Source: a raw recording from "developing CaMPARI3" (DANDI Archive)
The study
CaMPARI is a fluorescent calcium sensor that violet light converts permanently from green to red while calcium is high. Its fluorescence also dims reversibly when it binds calcium. To develop CaMPARI3, the authors expressed CaMPARI1 and candidate variants in mice with viral vectors and compared them by two-photon imaging of visual cortex.

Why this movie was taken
It is one of many recordings made to compare variants. Living mouse phpV11-1 (P60, sex unknown) expresses CaMPARI1 variant 11 after retro-orbital injection of a PHP.N-capsid virus. Imaging is at 950 nm, 80 µm deep by the recording's name, during visual stimulation of unstored type and timing; violet-light timing is not given. Left: fluorescence, darker when calcium rises. Right: the same area, with dimming below each pixel's 85th percentile in this clip, in noise units, shown white. The clip covers 0 to 59.6 s in 150 frames, 0.4 s apart, each averaging 12 raw frames (30 per second), and is smoothed in time and space. It is a 172x172 px crop of a 512x512 field, placed using the authors' traces, so not a random sample. Scale unknown; motion and bleaching uncorrected. Faint flickering mottle is noise; tissue movement, bleaching, stray light or vessel shadows can also show.

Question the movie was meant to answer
Does this variant's fluorescence change in visual cortex during the recording, and if so, where, when and in which direction?

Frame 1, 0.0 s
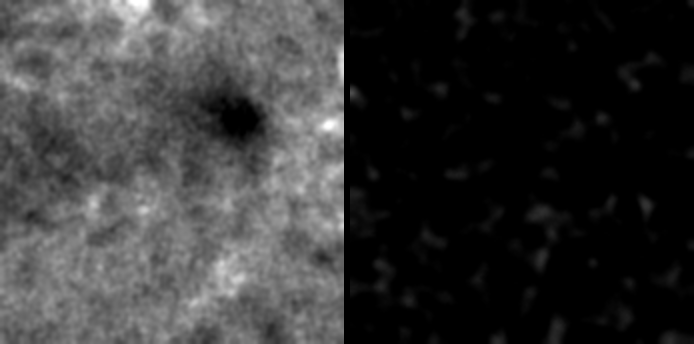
At 80 µm, the field probably lies in layer 1 of mouse visual cortex (cells less than 100 µm below the pia were taken as layer 1 in another V1 study, PMC11247929), where apical dendrites of deeper pyramidal neurons meet incoming axons among sparse interneurons and astrocytes. The PHP.N virus, injected into the blood, has delivered CaMPARI1 variant 11 to this tissue. The fluorescence fills it almost continuously, as expected of neuropil. A few bright patches have dark centres, below the vessel and to its lower left; these are probably cell bodies with sensor in the cytoplasm and little in the nucleus.

When neurons fire, or synapses drive their dendrites, calcium enters through voltage-gated channels and receptors, then is pumped out or stored again within about a second. Calcium-bound CaMPARI dims reversibly, so activity should appear as a darkening that recovers. Violet light during high calcium would instead convert the protein permanently, a lasting loss of green. The recording tests whether visual drive moves this variant's signal, and whether single cells or the shared neuropil respond.

At the start, the tissue looks quiet: the dimming map holds only faint scattered specks at noise level, with none outlining a cell or process. The round dark gap in the neuropil is dark in raw fluorescence but not in the dimming map, so it reflects missing sensor rather than high calcium, most likely a penetrating blood vessel with the shadow it casts.

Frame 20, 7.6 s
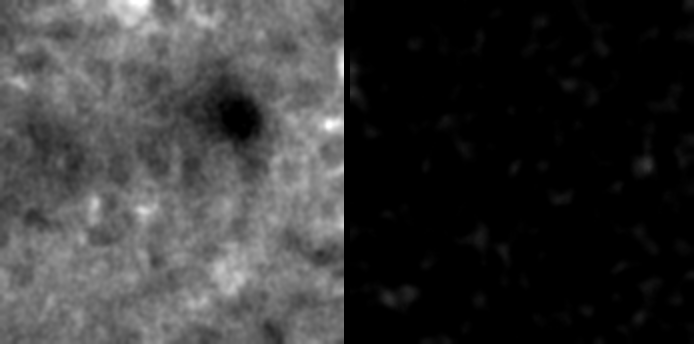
The neuropil stays near its resting calcium level over these 7.6 s, with no cell or process showing a response. The faint specks in the dimming map thin out until almost none are left at 4.0 to 5.2 s, then return scattered in new places by 6.4 s. Calcium entry into one dendrite or cell should instead darken the same structure over successive frames and then recover.

The thinning spans the whole field because the tissue is slightly brighter for those few seconds: fluorescence rises about 1% by 5.2 s in every quarter of the field, then falls back by about 7 s. A small dip in shared neuropil calcium could do this, but so could a change in laser power or collected light. The cells hold their positions and the tissue stays equally sharp, so nothing points to movement.

The vessel gap keeps roughly its size, so no clear dilation accompanies this. Green fluorescence shows no lasting loss, and so no sign of photoconversion. Without stimulus times, this quiet stretch cannot tell an absent visual drive from a weak sensor response.

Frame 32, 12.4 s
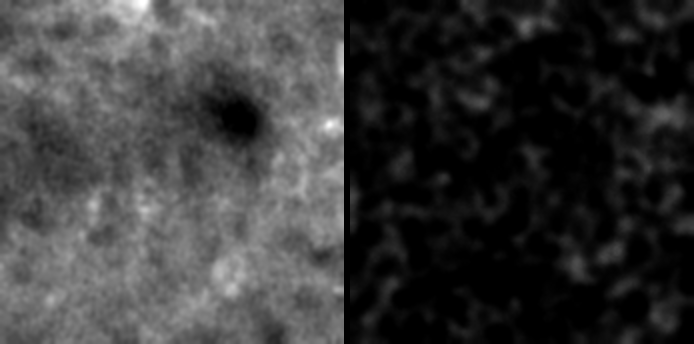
The neuropil dims weakly across much of the field at 12.4 s, the broadest change so far. Until 10.8 s the tissue stays quiet, with only changing specks; a few more appear at 11.6 s, and within the next 0.8 s they become a faint mesh, somewhat stronger to the right of and below the vessel. Average fluorescence falls by almost 2%, and every quarter of the field takes part. The mesh outlines no cell body or single dendrite, so if calcium caused it, many fine axons and dendrites probably became active together, as a shared visual input or a change in arousal could make them do.

A drop in laser power or collected light could also dim everything at once. Tissue movement has less support: nothing shifts sideways and the tissue as a whole stays as sharp as before, although a small change in depth cannot be excluded. The vessel gap is largely absent from the map, as expected where there is little sensor to dim. With the dimming only just reaching this strength, neither its duration nor its recovery can be judged yet.

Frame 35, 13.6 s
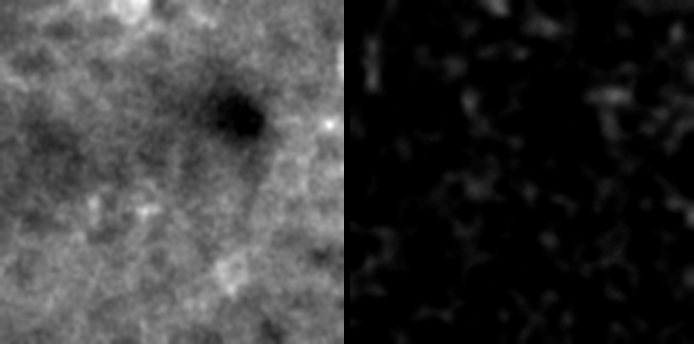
The neuropil recovers most of its weak dimming, so the change was brief and largely reversible. The mesh is slightly more widespread at 12.8 s, when average fluorescence is about 2% down, thins by 13.2 s, and by 13.6 s has mostly broken up into scattered patches, a course of roughly 1.5 s that the temporal smoothing may lengthen. Bleaching or photoconversion cannot explain the part that recovers. It would fit calcium rising slightly in many fine axons and dendrites, then being pumped out or stored as the sensor released it.

A brief fall in laser power or collected light would look the same, since all parts of the field dim and recover together. The cells keep their positions, and the tissue does not blur during the dimming, so a shift of the focal plane is not shown, though a small one remains possible. About half of the lost brightness has returned by 13.6 s.

A narrow patch far from the vessel, near the upper left edge, strengthens while the rest fades. It could be a single process becoming active, or noise carried over a few frames; whether it recovers is untested.

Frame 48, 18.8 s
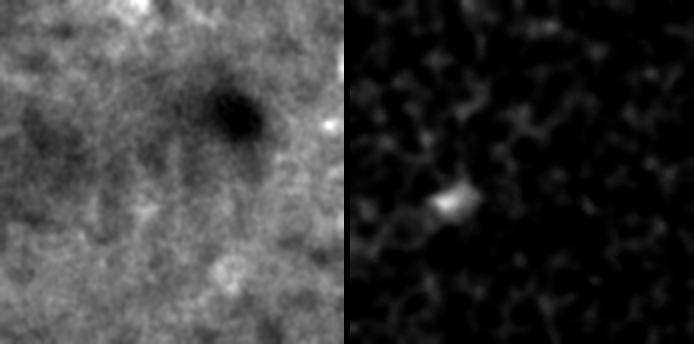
A small cell below and to the left of the vessel dims sharply, the first strong candidate for a calcium rise in this recording. It is near noise level at 18.0 s, already visible at 18.4 s, and by 18.8 s is a patch many times larger than the usual specks. The dimming covers a small ring of sensor around a dark centre, and is strongest on the ring's bright left rim, which fades into the neuropil. That shape is expected of a cell body whose nucleus holds little sensor, so this is probably a layer 1 interneuron, or another neuron close to the layer 2 border. An onset within about a second fits spiking that opens voltage-gated channels, so that calcium binds the sensor.

Sideways movement explains it poorly, because the vessel and the neighbouring bright spots hold position. A faint mesh also returns, mostly in the left half of the upper field, but is far weaker. Recovery has yet to be seen.

The earlier narrow patch near the upper left edge is gone by 14.4 s. A compact spot above and to the right of the vessel grows from 16.8 s, dims by about 5% at 17.6 s and is back by 18.8 s. It follows the course of a small calcium transient, but chance brightenings elsewhere are as large, so it stays a weak candidate.

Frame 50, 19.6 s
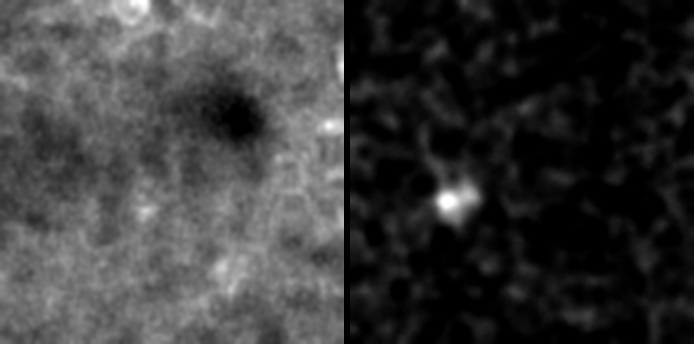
The small cell below and to the left of the vessel keeps its calcium high, and probably gains more, since its dimming deepens sharply by 19.2 s and is about as strong at 19.6 s. The bright left rim has lost about 16% of its measured fluorescence and the opposite rim about 9%. Over a second of dimming suggests repeated spiking or a prolonged event, although slow calcium release by the sensor and the temporal smoothing could also stretch a short burst. CaMPARI1 is known for slow calcium unbinding (PMC6202339); this variant's own rate is not given here.

By 19.6 s the signal has resolved into a strong round core and a weaker lobe toward the vessel. These lie on opposite sides of the ring, with the dark centre between them, so they are most simply two parts of one cell body with sensor in its cytoplasm. The brighter side gives the larger signal, so the difference need not mean more calcium there. A thin, faint strand also runs up and left from the core in the last two frames; it may be a dendrite sharing the calcium rise, but is barely above the mesh.

A second ring-shaped cell, below the vessel, changes by little more than 1%, so the event belongs to one cell rather than to the whole plane. Recovery has not begun.

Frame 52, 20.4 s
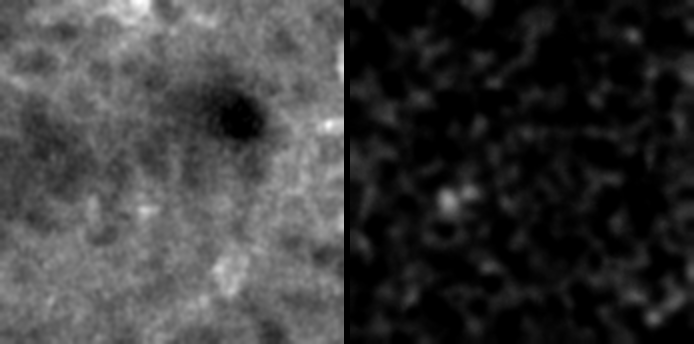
The small cell below and to the left of the vessel is now clearing its calcium. Its dimming falls at each step, from its greatest at 19.2 to 19.6 s to roughly two thirds of that by 20.4 s, and the bright rim in raw fluorescence that had faded is returning. This is the expected reversible response: pumps and internal stores lower calcium, and the sensor releases it and brightens. Lasting photoconversion or bleaching cannot explain the recovered part. The fall is somewhat slower than the onset, as calcium transients usually are, though the sensor's release rate and the smoothing may also shape it.

The core and the lobe fade in place and over the same frames, separating into two spots on opposite sides of the dark centre. That fits the cytoplasm of one cell body around its nucleus better than two processes that happened to be driven together, although labelling alone cannot prove they are joined. The thin strand is lost by 20.0 s; a fine dendrite would clear calcium faster, but the strand was more likely noise.

A short streak near the lower right corner dims faintly at 20.0 and 20.4 s, too weak to call activity yet.

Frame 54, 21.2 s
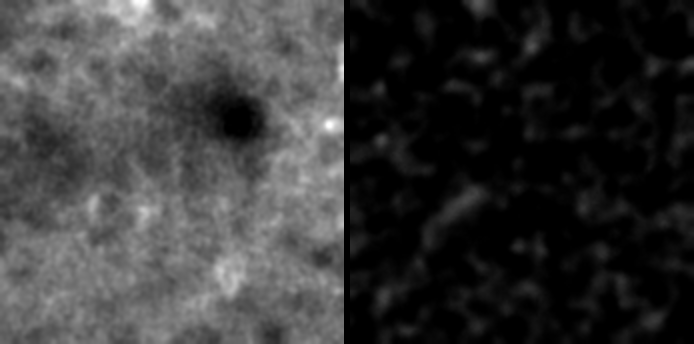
The cell below and to the left of the vessel has nearly returned to resting calcium, about 2.5 s after its dimming stood out. Its bright left rim keeps little more than a third of its greatest dimming at 20.8 s and only about a tenth at 21.2 s. Most bound calcium has therefore probably left the sensor, with no lasting loss of green that would suggest photoconversion.

The last weak dimming forms a straight streak through the sites of the core and lobe, reaching a little beyond both. The far rim and the dark centre are still slightly dim while the left rim is almost back, which could make this shape. Slower clearance on one side of the cell is possible, and so is a dendrite crossing under it, but the remainder is close to noise. It is not evidence against a cell body: at rest the ring around the dark centre is still there, and both of its sides responded.

The streak near the lower right corner fades to noise, giving no sustained response there.

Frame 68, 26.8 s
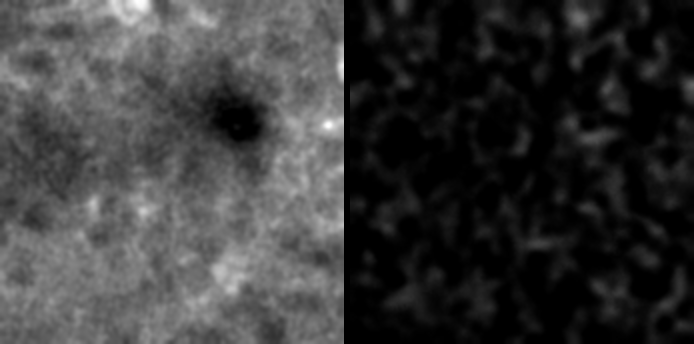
The cell below and to the left of the vessel finishes clearing its calcium and then stays at rest. Its last streak of dimming is gone by 22.0 s, its bright rim regains its earlier fluorescence, and nothing stands out there through 26.8 s. The response was therefore a single transient of roughly three seconds, without a repeat in the next five. With full recovery in this cell, photoconversion is not seen. Any visual drive in this stretch did not evoke a second visible event, but the stimulus times are unknown.

The surrounding neuropil stays weakly dimmed from 22.0 s, about 1.5% below its level in the first 11 s, and at 26.8 s a faint mesh strengthens across much of the field, somewhat more on the vessel's side. Slight shared activity in many fine processes could do this, on top of slow bleaching. A change in laser power or collected light is at least as likely. The faint ring below and to the right of the vessel is probably another cell body: it is there throughout and does not respond.

A small patch below and to the right of the vessel, at 22.0 and 23.2 s, stays too close to noise to call a calcium rise.

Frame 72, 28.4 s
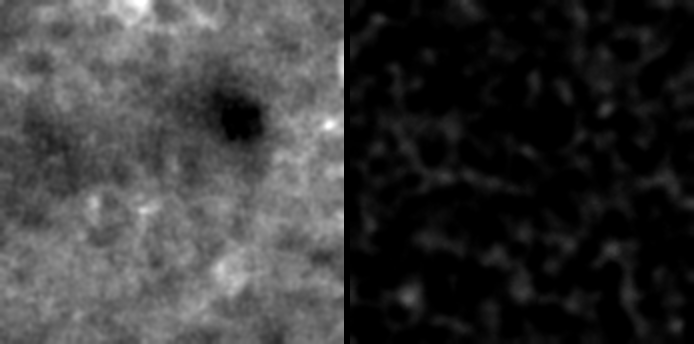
The neuropil returns to its level before the faint shared dimming. The mesh persists at 27.2 and 27.6 s, then thins across most of the field by 28.4 s, most clearly around and above the vessel. Average fluorescence falls by less than 1% and comes back, so this dip, shallower than the one near 12.4 s, adds no lasting loss of green. Many fine axons and dendrites could have shared a small calcium rise and then cleared it.

A brief change in laser power or collected light would dim every part of the field in the same way. The cells keep their positions and the tissue stays equally sharp through the dip, so a shift of the focal plane is not shown, though a small one cannot be excluded. Calcium and light level therefore remain inseparable.

No single process responds convincingly. A short bar below the vessel, dim at 26.8 and 27.2 s, is lost by 27.6 s. A thin line below and to the left of the vessel at 28.0 and 28.4 s could be a dendrite, but it is far weaker than the 19 s transient and close to noise.

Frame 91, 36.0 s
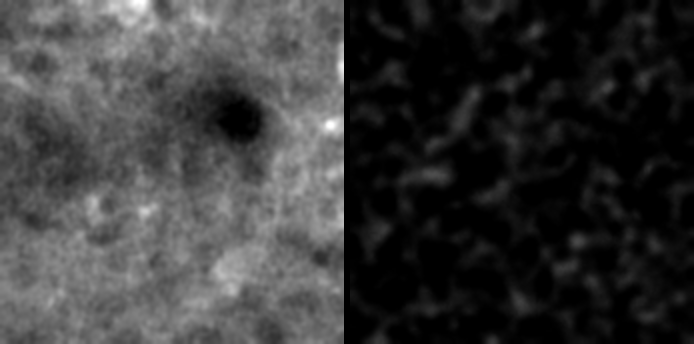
The neuropil settles toward resting calcium, then dims weakly again. By 30.8 to 32.0 s the dimming map is nearly empty, so the last shared dimming has reversed. Fluorescence nevertheless stays about 1% below its average in the first 11 s. That small lasting fall is shared by the whole field, as slow bleaching or a drift in light level would be; photoconversion of every process at once is less likely, but cannot be excluded without a red signal.

At 33.6 s a curved patch dims well to the left of the vessel, in tissue with less fluorescence. Weaker dimming stays in that neighbourhood at 34.8 s and appears as a short bar nearby at 36.0 s. A small group of dendrites or axons could be holding slightly raised calcium, but the shape changes each time, so no single process can be followed, and the signal is far weaker than the 19 s transient.

By 36.0 s a faint mesh and an oblique streak left of the vessel join it. Shared activity is possible, and so is a small fall in collected light; the cells hold position and the tissue does not blur. Nothing resembling the 19 s response is seen again.

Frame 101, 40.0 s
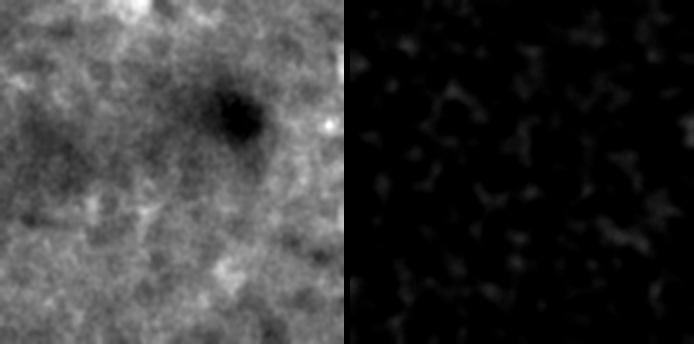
The neuropil returns toward resting calcium and stays there apart from one brief, weak dimming. The mesh seen at 36.0 s thins within 0.8 s, and both the bar and the oblique streak left of the vessel are lost with it, so neither marks sustained activity in a dendrite. A fainter mesh returns at 38.0 s, mainly above and to the right of the vessel, and has largely faded by 39.2 s. Many fine processes could have shared a small calcium rise, but the change is under 1% of the fluorescence, small enough for a fluctuation in laser power or collected light. The tissue shows no movement that would account for it.

A short curved line left of and slightly below the vessel holds its place from 38.8 to 39.2 s, then weakens by 40.0 s. It could be one dendrite, but is barely above noise. The cell active at 19 s remains at rest, now about 18 s after it recovered, so its response still looks like an isolated event rather than a regular one.

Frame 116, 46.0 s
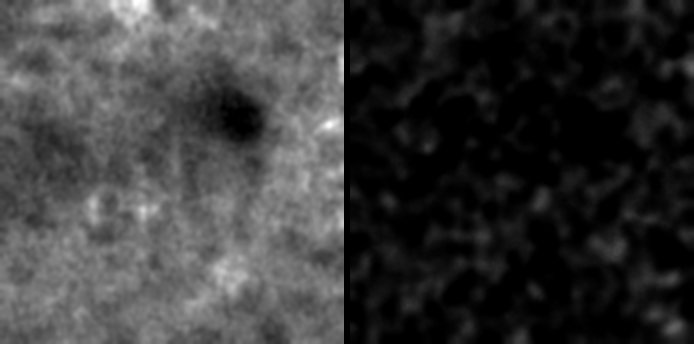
The neuropil dims weakly twice in these six seconds, with a return close to rest in between. At 42.0 s a faint mesh spreads mainly left of and below the vessel, and it has thinned by 43.2 s. The tissue is quiet by 44.8 s; dimming starts again at 45.6 s, and at 46.0 s a broader mesh appears, strongest below the vessel and toward the lower right. Many fine axons and dendrites could share a small calcium rise at these moments. Each dip is about 1% or less, however, so a fluctuation in laser power or collected light would also suffice, and nothing moves sideways with them.

No process shows a sustained response. A compact spot below and to the left of the vessel at 42.0 s is gone by 43.2 s, and the patches at 46.0 s are already faintly present at 45.6 s, so their recovery is untested. All are far weaker than the 19 s transient, which remains the only convincing local calcium response.

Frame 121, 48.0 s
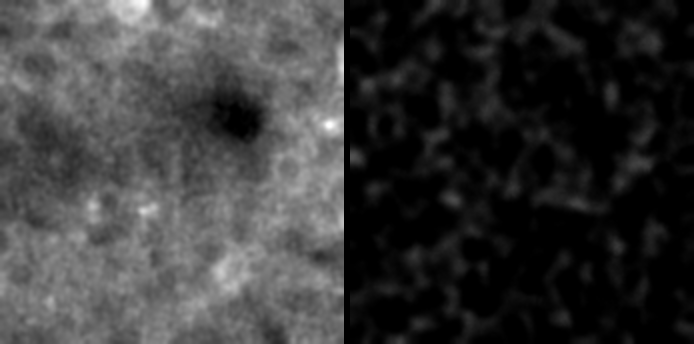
The neuropil stays weakly dimmed for these two seconds rather than returning clearly to rest, but the dimming moves. The patches toward the lower right fade by 47.2 s, so they mark no lasting activity, while by 48.0 s the faint mesh lies more in the upper and left parts of the field. Calcium could be rising slightly in different groups of fine axons and dendrites, but noise on a slightly lowered fluorescence would also make a mesh that changes places.

Two elongated sites come closest to single processes. An oblique bar below the vessel is clearest at 46.4 and 46.8 s, then breaks up by 47.2 s. A thin line nearby forms at 47.6 s and strengthens slightly at 48.0 s; it could be a dendrite gaining calcium, and its recovery is untested.

The cell active at 19 s shows a faint compact dimming again by 47.6 to 48.0 s, mainly on its bright rim, where fluorescence drops by several percent. Over the whole cell the change is about a fifth of the first response or less, and other sites fluctuate as much, so it is at most a hint of a second, smaller calcium rise.

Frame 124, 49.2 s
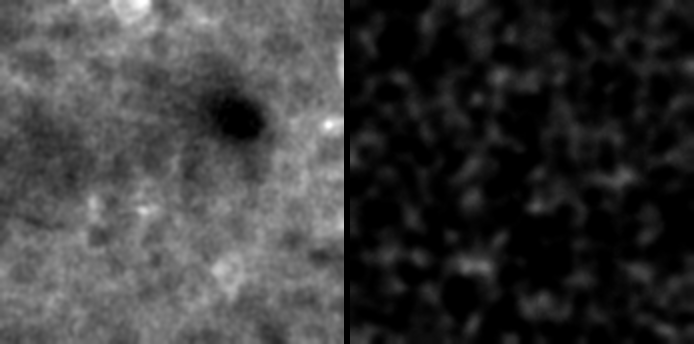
The neuropil remains weakly dimmed, and by 49.2 s the faint mesh has spread more evenly, returning to the right of and below the vessel. Slight calcium rises shared among many axons and dendrites could do this. A small fall in laser power or collected light is at least as likely, since the vessel gap, where little sensor lies, also dims slightly at 48.8 and 49.2 s.

The thin line below the vessel breaks into separate spots at 48.4 s and is lost by 49.2 s. It never strengthened as one structure, so a dendrite filling with calcium is now less likely there than noise. The faint dimming on the rim of the cell active at 19 s also weakens, with that rim mostly recovered by 49.2 s.

A short bar farther below and to the left forms at 48.8 s and strengthens in place at 49.2 s. Two frames of growth fit early calcium entry into a dendrite segment or a small bundle of processes. Yet it is far weaker than the 19 s transient, it rises along with the mesh, and its recovery is still untested.

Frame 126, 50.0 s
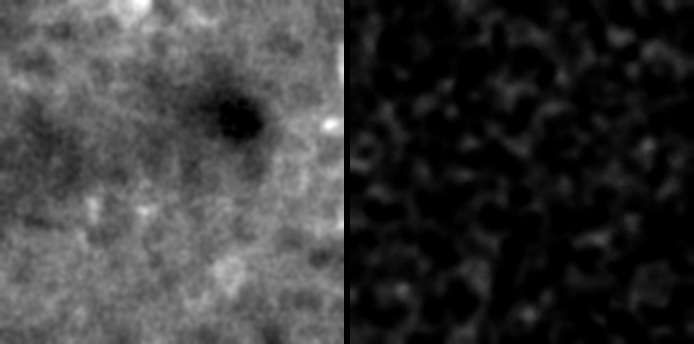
The neuropil stays weakly dimmed as a whole, but no single process holds a calcium rise. The short bar far below and to the left of the vessel, which had grown for two frames, weakens at 49.6 s and is only a faint smudge by 50.0 s. A dendrite segment clearing a small calcium load could do this within a second. Its dimming never rose far above the mesh, though, so noise carried across frames by the smoothing explains it as well.

An elongated patch right of and below the vessel also persists to 49.6 s and is lost by 50.0 s, while a new short bar below the vessel strengthens slightly, its recovery untested. The weak dimming is therefore changing places rather than building at one site, unlike the 19 s transient in one cell. Average fluorescence begins to rise again over these frames, so whatever lowered it is easing; the tissue shows no shift that would explain the change.

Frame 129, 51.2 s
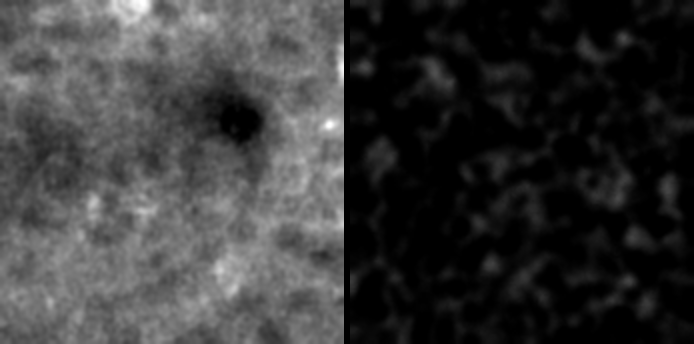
The neuropil stays weakly dimmed, still without a sustained calcium rise in any one process. The short bar below the vessel, whose recovery was untested, holds its place at 50.4 s, rounds and weakens by 50.8 s and is lost by 51.2 s. A dendrite segment clearing a small calcium load could follow this course, but the bar never rose far above the mesh, so noise stretched by the smoothing fits equally well.

As it fades, a patch just below and to the right of the vessel strengthens by 50.8 s, then opens into a ring-like outline by 51.2 s. One cell with calcium beneath its membrane is conceivable, but the outline does not match the ring-shaped cell that lies next to it in raw fluorescence, and its dimming is close to that of the surrounding mesh. Chance grouping of noise is therefore more likely. The cells keep their positions, so movement need not be invoked. Nothing approaches the 19 s transient.

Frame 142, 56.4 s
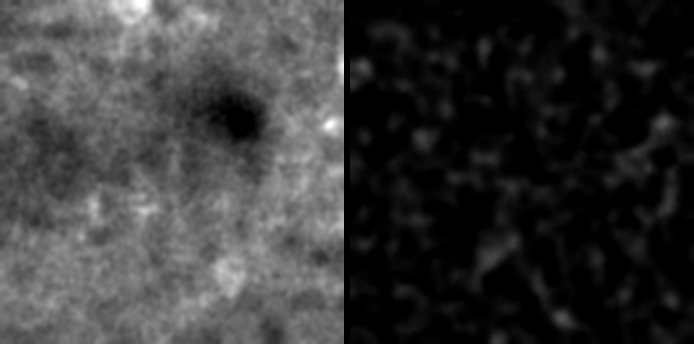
The neuropil relaxes toward resting calcium, then dims slightly again, still without a strong response in any one process. The mesh persists at 52.0 and 52.8 s, thins by 53.6 to 54.8 s and partly returns by 56.4 s. The ring-like patch beside the vessel has lost its outline by 52.0 s, so calcium beneath the membrane of one cell is now unlikely there.

The best local candidate lies below and to the left of the vessel. A small spot at 54.8 s stays in place at 55.6 s and lies at the upper end of a larger oblique patch by 56.4 s. A dendrite segment gaining calcium could do this, but the dimming is far weaker than at 19 s and its recovery is untested. A streak right of the vessel also appears by 56.4 s, near the bright spot. It is no stronger than dimming that comes and goes elsewhere, and the bright spot itself keeps its place, so neither calcium nor movement is established there.

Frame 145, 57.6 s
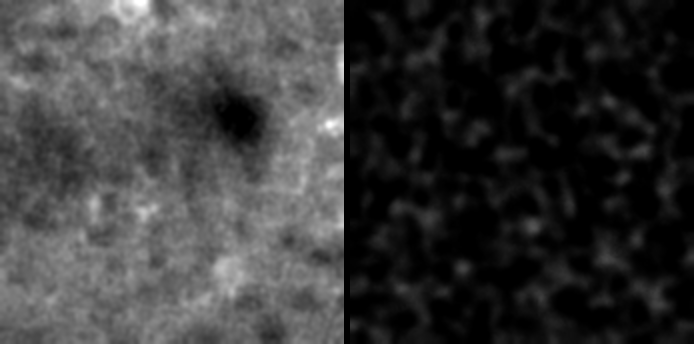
The neuropil stays weakly dimmed, and the sites that stood out at 56.4 s do not become sustained responses. The oblique patch below and to the left of the vessel shrinks to a faint spot by 56.8 s and is lost by 57.2 s. A dendrite segment could clear a small calcium load this fast, but the patch never rose far above the mesh and broke up as it faded, so noise stretched by the smoothing is at least as likely. The streak right of and below the vessel contracts to a patch, then splits into separate spots, which weakens the case for one active process.

By 57.6 s the mesh covers the field more evenly. Many fine axons and dendrites could share a slight calcium rise, but average fluorescence has fallen by only about 0.3% since 56.4 s, so a small change in light level would do as well. The tissue does not move sideways. A compact spot below the vessel strengthens from 57.2 to 57.6 s; it is far weaker than the 19 s transient, and its recovery is untested.

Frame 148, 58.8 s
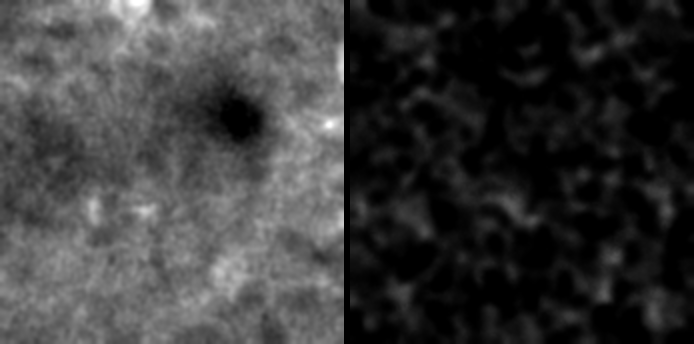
The neuropil stays weakly dimmed, with its faint mesh still changing places and no strong calcium rise in any one process. The compact spot below the vessel weakens from 58.0 s and loses its separate outline by 58.8 s, so it was brief and close to noise. A patch near the upper left edge strengthens to 58.4 s, then fades.

Two new shapes last slightly longer. A hooked line left of the vessel appears at 58.0 s and is still visible at 58.8 s, although its outline changes. An oblique streak below and to the left of the vessel gathers by 58.8 s near the lost spot. Either could be a dendrite gaining a little calcium, but both are far weaker than the 19 s transient, and little of the clip is left to show recovery.

A fall in collected light is a rival explanation for the general dimming: the vessel gap, which holds little sensor, begins to dim at 58.8 s too. Movement has less support, because the cells and bright spots keep their positions.

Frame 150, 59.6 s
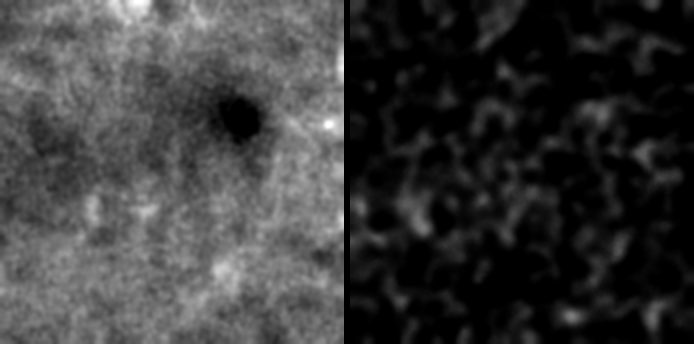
The neuropil ends the clip weakly dimmed, with no second strong calcium response. The hooked line left of the vessel is lost by 59.2 s, while the oblique streak below it broadens and then breaks into the mesh by 59.6 s, so neither behaved like a dendrite holding calcium. A patch farther left strengthens in place over these three frames. It could be a process gaining a little calcium, but it stays weak and its recovery is not recorded.

The vessel gap dims more than at any earlier time. Little sensor lies there, so calcium is a poor explanation; less scattered light reaching the gap, or a slight change in the vessel or its depth, fits better and warns against reading the broad dimming as activity. The last frame is also less smoothed than the others, so it looks sharper and more speckled.

Over the minute, variant 11 gave one convincing signal: local, reversible dimming near 19 s, probably a calcium transient in one small cell body. Its link to visual stimulation is untested and the broad dimming remains ambiguous. The whole field ends about 2% less fluorescent than in its first 11 s, as slow bleaching could cause, while the active cell itself recovered after its event.

